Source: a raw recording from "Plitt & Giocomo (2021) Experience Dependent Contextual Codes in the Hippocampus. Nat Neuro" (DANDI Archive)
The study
The authors image hippocampal CA1 in head-fixed mice running virtual linear tracks whose appearance is blended between two extremes (morph 0 and 1), and ask how prior experience shapes the way CA1 represents position and context.

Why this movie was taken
It is one of many sessions from mice with different training. Male wild-type mouse R6 is from the rare morph group, trained largely on the extremes. Two-photon imaging of the CA1 pyramidal cell layer; neurons express jGCaMP7f (AAV1-syn), brighter as calcium rises. Left: fluorescence. Right: same field, rise above each pixel's clip median divided by local noise; active cells are bright spots, fine speckle is noise. Clip 0 to 44.95 s, 140 frames, about 0.32 s apart; scale not recorded. Lap 7 (morph 0) 2.8-34.7 s; lap 8 (morph 1) from 40.2 s to past the end; speed near 0 at 18-22 s; reward at 28.4 s (359 cm); licking 28.4-29.4 s. Five raw frames are averaged per frame, with 2x2 binning and smoothing over neighbouring frames, so fast events are blurred. Frames were rigidly aligned (largest shift 4.6 px); remaining movement may still change brightness. The excerpt was not chosen for its content and may be uneventful.

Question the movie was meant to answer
Which parts of the field change in brightness, when, and is there any relation to running, track position, reward or lap?

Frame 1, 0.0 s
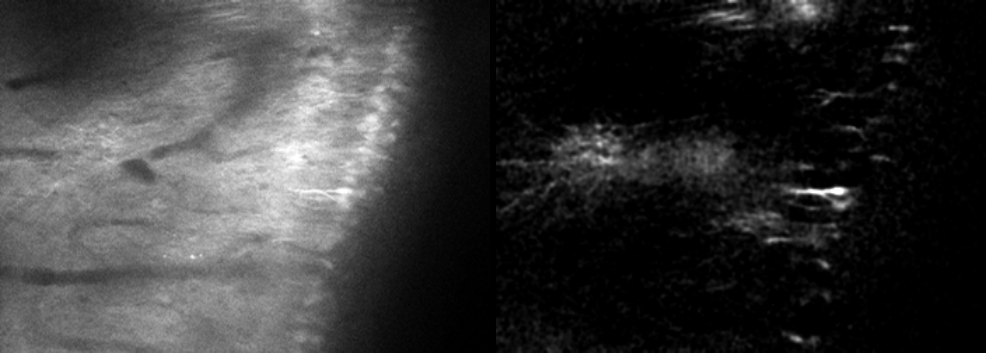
CA1 pyramidal neurons receive input from CA3 and entorhinal cortex on their dendrites, while local interneurons limit when they fire. Spikes and strong dendritic depolarisation open voltage-gated calcium channels; jGCaMP7f binds the entering calcium and brightens, then dims over hundreds of milliseconds as calcium is cleared. In other recordings, many of these cells fire in place fields and change their firing when the surroundings change. Here the mouse will run a morph 0 lap and then begin a morph 1 lap, which tests whether activity follows position, context, running or reward.

At this moment lap 7 has not started, yet the tissue is already active. Calcium is strongly raised in a pair of thin, roughly parallel processes near the edge of the labelled tissue, probably dendrites, with weaker short segments along that border; because so many lie on a brightness edge, residual movement may contribute. Farther into the tissue, a patch with fine radiating branches and a diffuse band beside it are raised too, suggesting shared neuropil activity or out-of-focus cells. Unlabelled blood vessels cross as dark channels. Few distinct round somata are resolved, so much of the signal probably comes from neurites, and it cannot yet be assigned to place cells.

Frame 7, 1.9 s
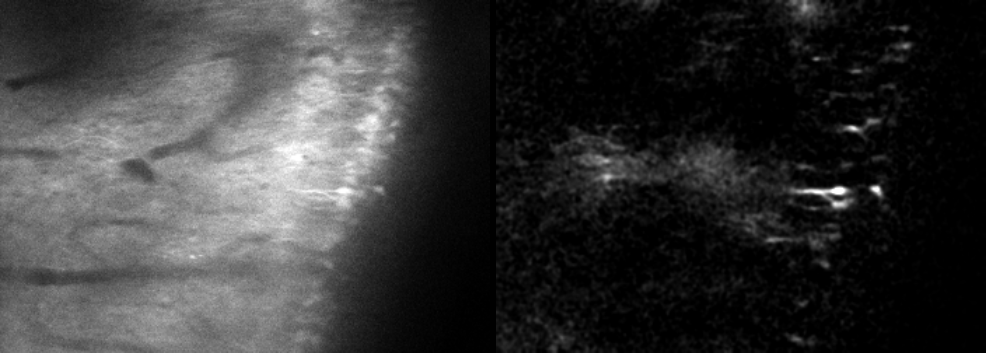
Activity before lap 7 is shifting between local groups of neurites rather than rising or falling across the tissue. The branching patch deep in the tissue loses calcium gradually: its outer branches dim over about 2 s and leave a few small hot spots, as expected if input or spiking has waned and pumps are clearing calcium, with branches differing in how fast they recover. The diffuse band beside it fades less, so the two are probably not one source.

The parallel pair at the border stays strongly raised. Because jGCaMP7f usually dims within hundreds of milliseconds, this suggests repeated firing. From about 1 s a compact spot just beyond them lights up, as does a short segment farther along the border. The spot is also visible in the raw fluorescence, so it is probably true calcium entry, though small movements could still add to it. The swellings on these border processes may be somata with proximal dendrites. Lap onset and reward cannot explain these changes, since neither has occurred.

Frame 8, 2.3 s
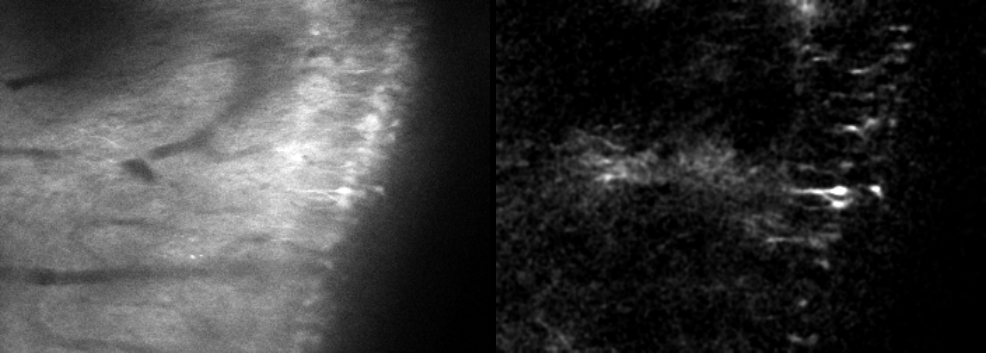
The border neurites keep their calcium high just before lap 7, but a small displacement of the tissue is now starting, so the latest rises cannot all be read as firing. The nearby vessel loses about a fifth of its dark area after staying steady since the start, and many border elements brighten together with it. The lower swelling gains more than the upper one in this step, and the deep patch stops fading; both may belong to the same displacement. The compact spot simply holds its level, which fits continued spiking with an indicator this fast, although temporal smoothing stretches each event.

The "parallel pair" is better described as a fork: a short oblique branch links the lower swelling to the upper process. This could be one neuron's branching dendrite, or two cells whose neurites overlap in this plane. A shared branch would help explain why both swellings are active together.

Farther along the border, a thin neurite brightens along more of its length and shows in the raw fluorescence too. Its rise began near 1.3-1.9 s, while the vessel was still steady, so a calcium rise is likely there. None of this can yet be tied to the lap.

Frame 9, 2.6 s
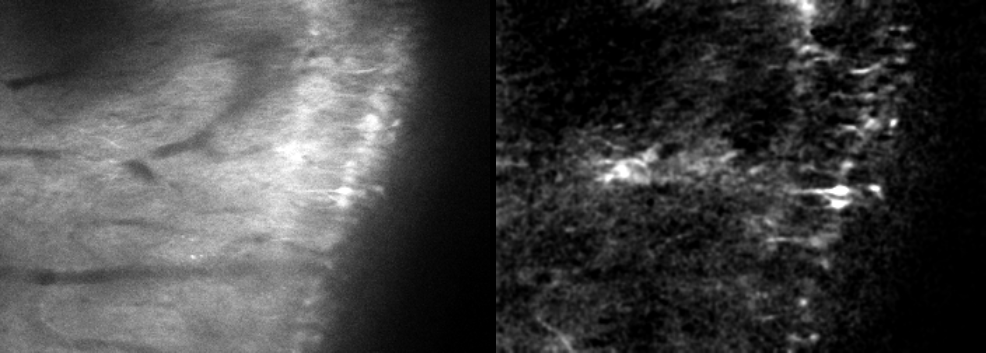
The field changes abruptly just before the lap's recorded start, but much of this is probably brain movement rather than neuronal firing. The strongest rise in the deep patch now sits on the margin of the dark blood vessel, forming a bright core and arc where the vessel has shrunk to about a third of its earlier dark area in the raw fluorescence. Labelled tissue moving into a space usually occupied by unlabelled blood would brighten without any calcium entry. What moved the brain is not shown: the mouse was already running at about 11 cm/s in the first 2 s, so this is not simply running onset.

The patch's earlier fading is a different matter, because the vessel outline was steady while it happened; it remains a calcium candidate. Weak brightening across much of the tissue and along many border neurites, plus a thin curved process appearing far from them, fits a slight focal shift, although arousal-related input could contribute. A compact spot on the outer border brightens steeply in raw fluorescence too, but in step with the vessel change, so it cannot be assigned to calcium. The forked neurites stay strongly raised, continuing their pre-lap activity.

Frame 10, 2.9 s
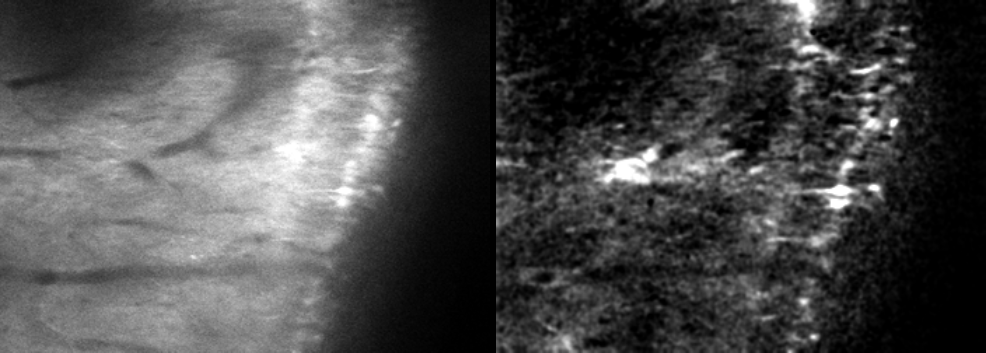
The first frame after lap 7 begins shows the brain displaced further still, so little of the change can be credited to the start of the track. The deep patch fills in from a core and arc to a solid bright area on the vessel margin, while the vessel shrinks to roughly a tenth of its pre-lap dark area in the raw fluorescence, and the long vessel stands out as a dark band in the rise image. Calcium entry would not darken a vessel, so a small shift in focus or position probably explains much of this. In-plane offsets between regions stay within about half a pixel, which favours focus. The mouse was already running, so running onset is not an obvious cause.

The forked neurites change little: both swellings stay strongly raised, the thin inward process holds its level, and the oblique link is partly lost in the glow of the swellings. Their calcium is therefore probably still sustained, though a shift of this size could hide small changes. A compact element just above the fork brightens and lengthens, but so do many border elements in this frame, so it need not be a separate neurite becoming active. The distant curved process is also brighter, supporting the focal-shift reading.

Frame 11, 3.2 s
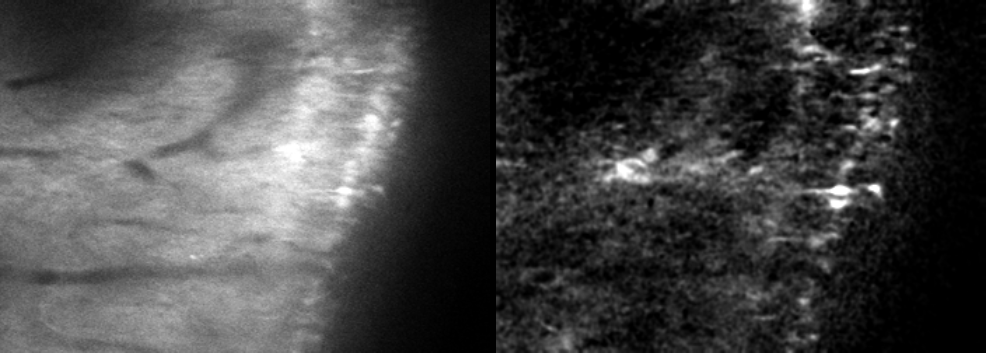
The tissue is settling back toward its usual position, and most of the brightness gained around lap onset is going with it. The deep patch dims from a solid bright area to a core and arc, while the short dark vessel segment beside it becomes fuller and darker in the raw fluorescence. Weak brightening across the surrounding tissue and many border neurites falls at the same time. Calcium clearance could contribute, but a shared decline alongside a changing vessel outline better fits recovery from a small movement.

The forked neurites behave differently: both swellings stay strongly raised, so their calcium is probably being sustained by continued firing that began before the lap. The spot just beyond them strengthens and is also visible in raw fluorescence, perhaps reflecting local calcium entry, although refocusing remains possible. The compact element above the fork dims with the general decline, which weakens the earlier idea that a separate neurite had become active.

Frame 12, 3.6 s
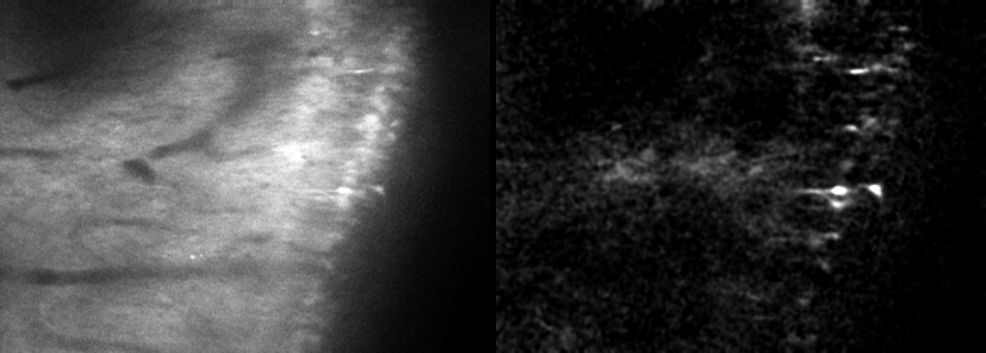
The tissue has almost finished returning to its usual position, and the widespread brightening around lap onset has largely gone with it. The deep patch collapses within one frame from a bright core and arc to a faint trace, while the neighbouring vessel segment becomes fuller and darker in the raw fluorescence. This strengthens the view that much of the patch's flare was displaced tissue rather than calcium. The diffuse band beside it fades much less, so it may carry a modest neuropil calcium signal of its own.

Against this decline, the elements around the fork diverge. The upper swelling stays strongly raised, its thin inward process dims gradually, and the spot beyond them grows brighter, also standing out in the raw fluorescence while everything around it falls. Local calcium is therefore probably rising in the spot. The lower swelling shrinks, but it gained the most during the displacement and has only fallen back toward its pre-lap level, so refocusing can explain its change and it is not yet evidence for a separate cell. The spot began brightening before the lap, so a track-position response is not established.

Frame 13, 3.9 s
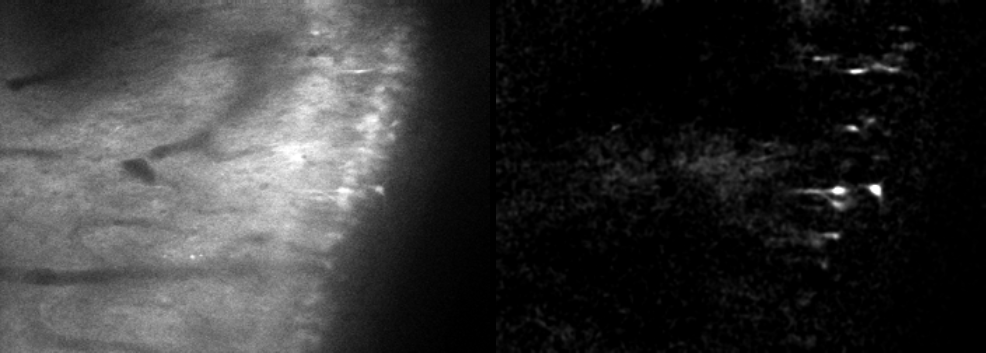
The neuropil band keeps a calcium signal of its own as the movement ends, while selected border neurites stay active, so calcium is elevated locally rather than across the whole CA1 field. The deep patch falls to about a third of its recent height above the surrounding tissue as the vessel returns past its starting outline. The diffuse band looks dimmer too, but only because the whole field has dimmed: measured against neighbouring tissue it has barely changed since before the lap, at roughly 5%. This supports a separate neuropil signal in the band, with the movement confined mostly to the vessel-side patch.

At the border, the spot beyond the fork stays strongly raised and the upper swelling dims only slightly, which fits continued firing with an indicator this fast. The thin neurite farther along the border brightens over more of its length at its outer end, against the general decline, so local calcium entry is plausible. A short segment on the other side of the fork holds its level. Refocusing could still contribute, and one lap start cannot establish a position response.

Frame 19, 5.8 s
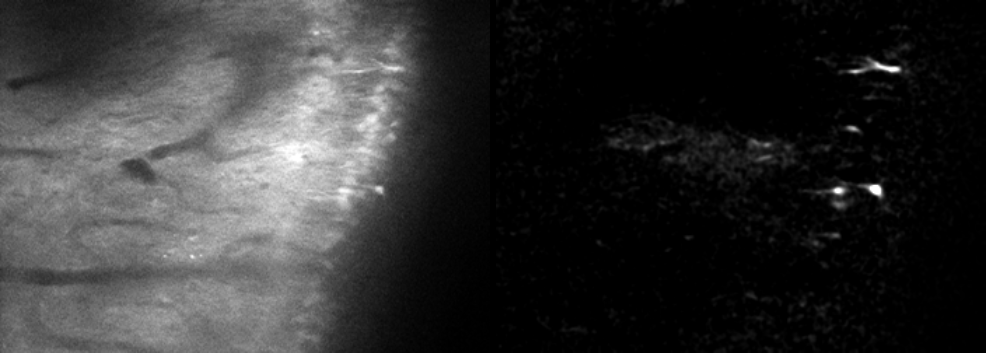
Early in lap 7, calcium activity concentrates in two border groups while the surrounding tissue quiets. The thin neurite farther along the border strengthens over about 2 s, mostly at its outer end, where a second branch becomes clear. That end also brightens in the raw fluorescence, so calcium is probably rising in one branching dendrite or two crossing ones. Its inner segment dims slightly, so a slow focal drift may contribute.

The compact spot stays strongly raised and extends a fine process toward the fork. This shape suggests a soma with a proximal dendrite, probably still firing. The fork fades instead: the lower swelling becomes faint, while the upper one shrinks only slightly as its inward process shortens. These unequal declines further suggest separate sources.

Inland, the neuropil activity is beginning to shift sideways, parallel to the border. The haze thins to show two short fine processes, and its centre slides by about 3% of the field's length along the border. Deep fibres reappear, but about 5% of that length away from the pre-lap patch, so different neurites are now active. The vessel outline is nearly steady, so this is probably a moving patch of calcium rather than displaced tissue. These gradual changes show no clear link to track position.

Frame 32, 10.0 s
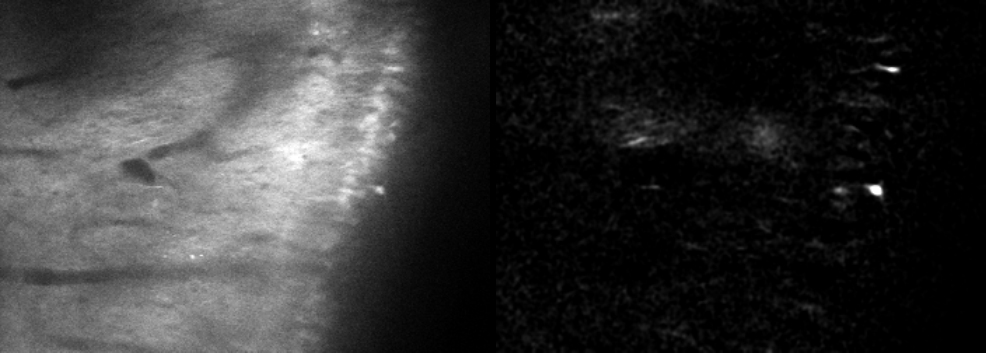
A neighbouring strip of deep fibres goes through its own slow rise and fall, the clearest candidate so far for a local calcium event in the neuropil. Its fine branches brighten from about 6.5 s, are strongest near 7.8 s, and fade by 10.0 s to one short fibre. They also stand out in the raw fluorescence, by more than 10%, while the neighbouring vessel changes by only a few percent. The movement explanation for the lap-onset flare therefore need not apply here. These are not the fibres that were active before the lap: the strip lies about 6% of the field's length farther along the border direction, and the old strip has fallen to baseline. Neuropil activity is therefore spreading sideways from one set of neurites to the next.

The haze nearer the border peaks with the fibres and also falls by about half, ending as a rounded patch, perhaps out-of-focus cells or local neuropil. A short process appears beside the vessel by 10.0 s, so slight refocusing remains possible.

At the border, the fork and branching neurite dim, while the compact spot remains strong without its fine process. Its persistence across several seconds of the lap argues against a narrow place field.

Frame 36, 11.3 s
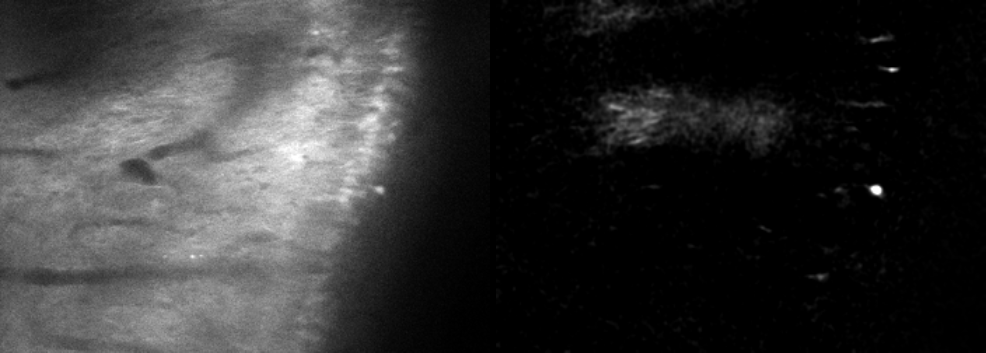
Neuropil activity steps sideways again: a new strip of fine neurites lights up just beyond the one that was fading at 10.0 s. From about 10.7 s several fibres brighten together, and by 11.3 s they form a continuous band with the haze nearer the border. Its centre lies about 7% of the field's length farther along the border direction than the strip active at 7.8 s. Deep fibres and haze shift together, which makes the haze less likely to be a single out-of-focus soma and more like neuropil or out-of-focus cells sharing the same activity. A smaller patch also glows near the edge of the field, ahead of the band.

Speckle and weak signals elsewhere fall meanwhile, so this is not a field-wide rise. The short process beside the vessel fades, so a small focal shift may contribute, but the vessel outline and the texture of the remaining tissue hardly change. That argues against the band being tissue that drifted into focus.

At the border, the compact spot stays strongly raised, still fitting repeated firing. The branching neurite farther along dims to its outer tip, while two other short processes near it sharpen. This is mid-lap, well before the stop and reward, so neither explains the rise; a position response would need more laps.

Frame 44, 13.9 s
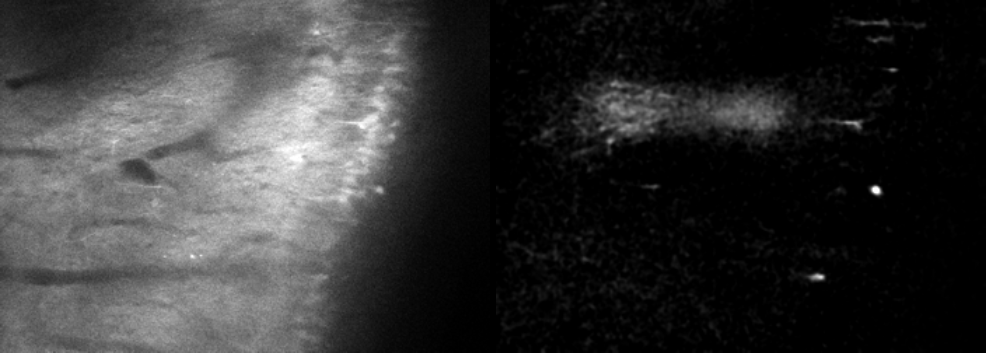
A neuron at the tissue border has begun a clear calcium event of its own. By about 12.0-12.3 s its small body and a tapering process pointing inward brighten, and by 12.9 s they stand out sharply in the raw fluorescence and stay raised to 13.9 s, so repeated spiking is likely.

The process points straight at the diffuse band, whose nearer end strengthens until about 12.9 s and then holds. The band could therefore include out-of-focus dendrites of this cell and its neighbours, although no continuous branch connects them. The deep fibres stay strongly raised throughout, dipping by less than a fifth near 12.9 s before recovering. Band and fibres have stopped moving sideways for now, holding one strip for about 3 s, so calcium is being sustained there rather than passing through as a brief pulse.

The process beside the vessel and widespread speckle return late, so a small focal shift may contribute to the recovery. Another border segment, rising since 11.3 s, condenses into a bright compact spot of comparable strength, while the older compact spot persists, a little dimmer. Both new events are mid-lap place-field candidates that other laps would have to confirm.

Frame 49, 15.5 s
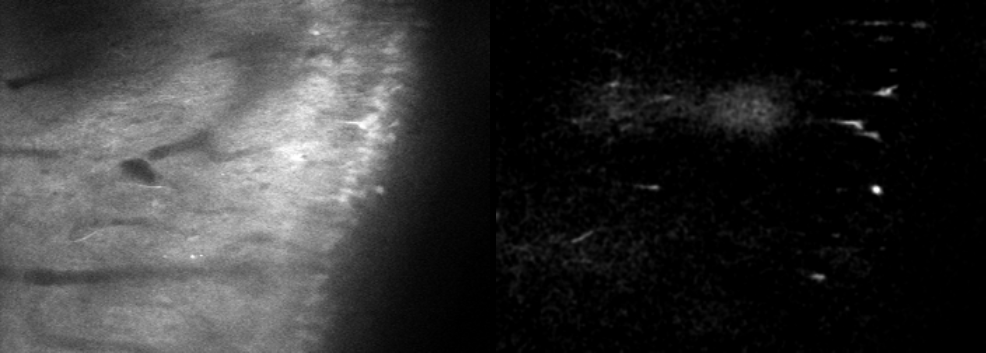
Calcium activity is moving out of the deep fibre patch and into a small cluster of border cells, still before the recorded stop. The deep fibres stay raised until about 14.2 s, then fade over the next second to a few short segments. The haze nearer the border dims more slowly, further evidence that the two have separate sources.

The border neuron that became active near 12.3 s keeps its body and inward process raised. A second element just outside it appears from 14.2 s and is clear by 14.6 s, either a continuation of that cell or an adjacent neurite. A neighbour farther along the border sharpens into a small branched shape by 15.5 s. Shared input or overlapping place fields could recruit neighbours this way, but one pass cannot show it.

A thin oblique process deep in the tissue also emerges, bright in the raw fluorescence, so calcium entry or slow refocusing could explain it. The compact spot persists slightly smaller, while the other border spot dims.

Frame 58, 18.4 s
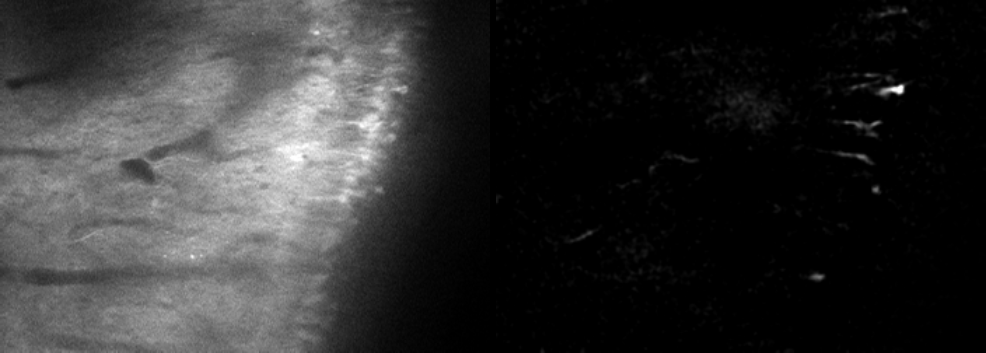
Activity passes between border cells as the mouse approaches its recorded stop at about 18 s. The neighbour that had sharpened by 15.5 s gains thin inward processes from about 16.5 s, and its body brightens steeply between about 17 and 18.1 s, also standing out in the raw fluorescence. Body and processes rising together suggest a neuron spiking repeatedly, with calcium entering its proximal dendrites. The compact spot, raised almost continuously since before the lap, loses most of its remaining signal, falling steadily from 15.5 s to a faint point by 18.4 s, so its firing has probably waned. Between them, another slender process appears by 18.1 s.

The deep fibres fade by 16.8 s and the haze nearer the border more slowly, so the two ends of the neuropil band may have separate sources, or its activity may linger nearer the cell bodies. What remains of the fibres edges a little farther along the border direction as it fades.

Beside the vessel, the short process disappears as a curved neurite emerges nearby. This exchange could reflect a small focal shift during slowing, which may also affect the border. Because the changes start before 18 s, slowing, position and postural movement cannot be separated.

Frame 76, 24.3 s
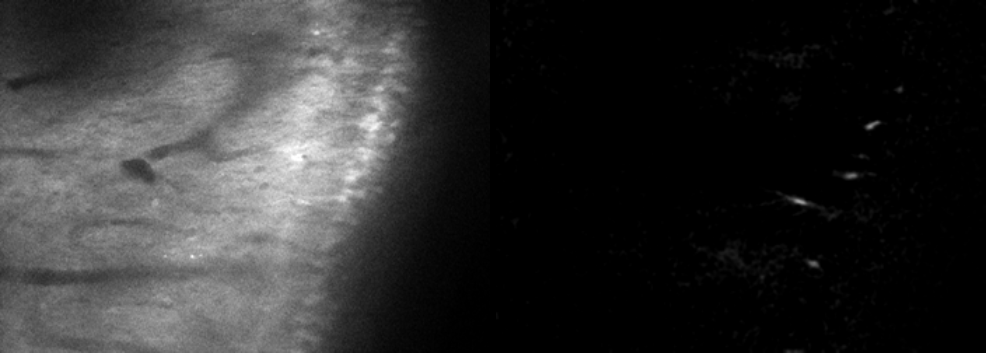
While the mouse is stopped, activity shifts from border cells to broad neuropil, then returns to a few cells once the stop ends. The border neuron that surged near 18 s loses its inward processes by 19.4 s and its body dims to a faint spot by 24.3 s, so its firing is probably waning. From 20.4 s two diffuse zones with fine fibres brighten, strongest around 21.3-22.3 s and almost gone by 24.3 s. One lies near the long vessel. The other overlaps the earlier haze but reaches beyond it: its fibres sit some 8% of the field's length farther along the border direction than those active at 14 s. The sideways advance of the neuropil activity has therefore continued although the mouse stood still, so track position and running are not needed to drive it. In other recordings, resting CA1 shows synchronous bursts during sharp-wave ripples; shared input of that kind could add to the rise, but ripples were not measured and would not explain a slow advance.

A different cell appears at 23.3 s, set slightly inward from the border: by 24.3 s its spindle-shaped body and fine processes are bright, probably from spiking. The mouse is moving again by then, so refocusing may contribute. Position and running cannot be separated for this cell, but reward is still 4 s away.

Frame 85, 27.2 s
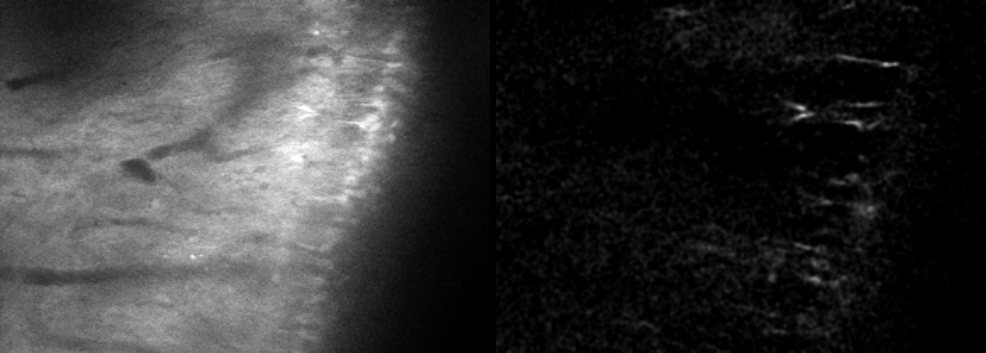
Activity passes to a new set of border neurites as the mouse nears the reward zone, while the spindle-shaped neuron stops firing strongly: its fine processes fade by about 25.9 s and its body is almost gone by 26.5 s. That gives it one transient of roughly 3 s, consistent with a brief spike burst or a passing place field.

Farther along the border, a tapering element with an inward process brightens from about 25 s and peaks near 26.5 s. It has the place and shape of the border neuron that began firing near 12 s, so it is probably the same cell active a second time, at a very different track position; a single place field is then less likely. A Y-shaped neurite deeper in brightens with it and stays raised through 27.2 s. Its arms open away from the border, like a branching dendrite. Backpropagating spikes cross a dendrite in milliseconds, so this second-long sequence more likely reflects accumulating calcium, separate cells or refocusing. A long thin process beyond them follows between 26.5 and 27.2 s. All stand out in the raw fluorescence, supporting calcium entry.

A border haze also builds slowly, perhaps an out-of-focus soma, and weak speckle spreads, so slight movement may contribute. Reward has not arrived, so it cannot have triggered these events; approach or position could have.

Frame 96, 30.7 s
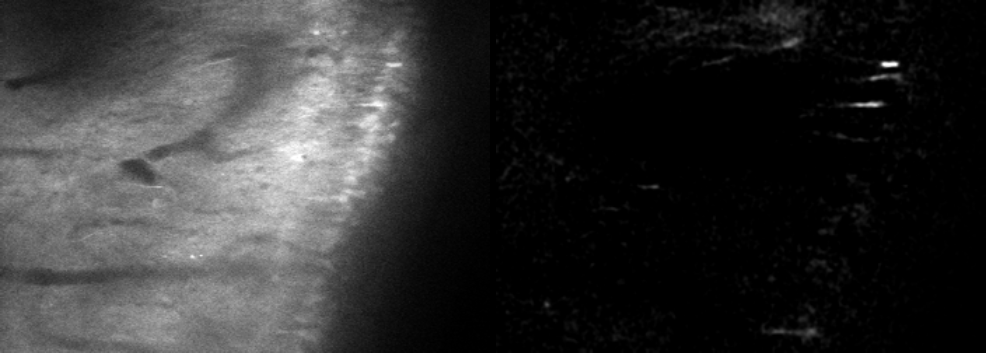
Around reward, calcium rises across many fibres in yet another strip of neuropil and in the haze nearer the border, then clears in about 2 s. The rise is faint by 27.2-27.8 s, clear at 28.5 s and strongest near 29.1-29.4 s, overlapping licking. By 30.7 s the fibres are mostly dark while the haze and an oblique process remain. Reward-related or arousal-linked input could add to it, but the rise begins before reward, and this strip is simply the next one along: it lies about 23% of the field's length beyond the strip active at 13 s, which is now at or below baseline. Since the start, neuropil activity has advanced parallel to the border at roughly 1.3% of that length per second, through running and the stop alike. In other mice given synapsin-driven viral indicators, slow, confined calcium "microwaves" cross CA1 as an artefact of expression (PMC11265795); this band resembles them, though the unrecorded scale prevents a comparison of speeds.

The border cells follow a different course. The Y-shaped neurite loses calcium steadily, whereas the outer end of the long process beyond it brightens and stays raised as its thin inner part fades, fitting continued spiking in a cell body or thick dendrite. A neighbouring process also strengthens, and another joins by 30.1 s. Both processes were active before reward, so it did not start them.

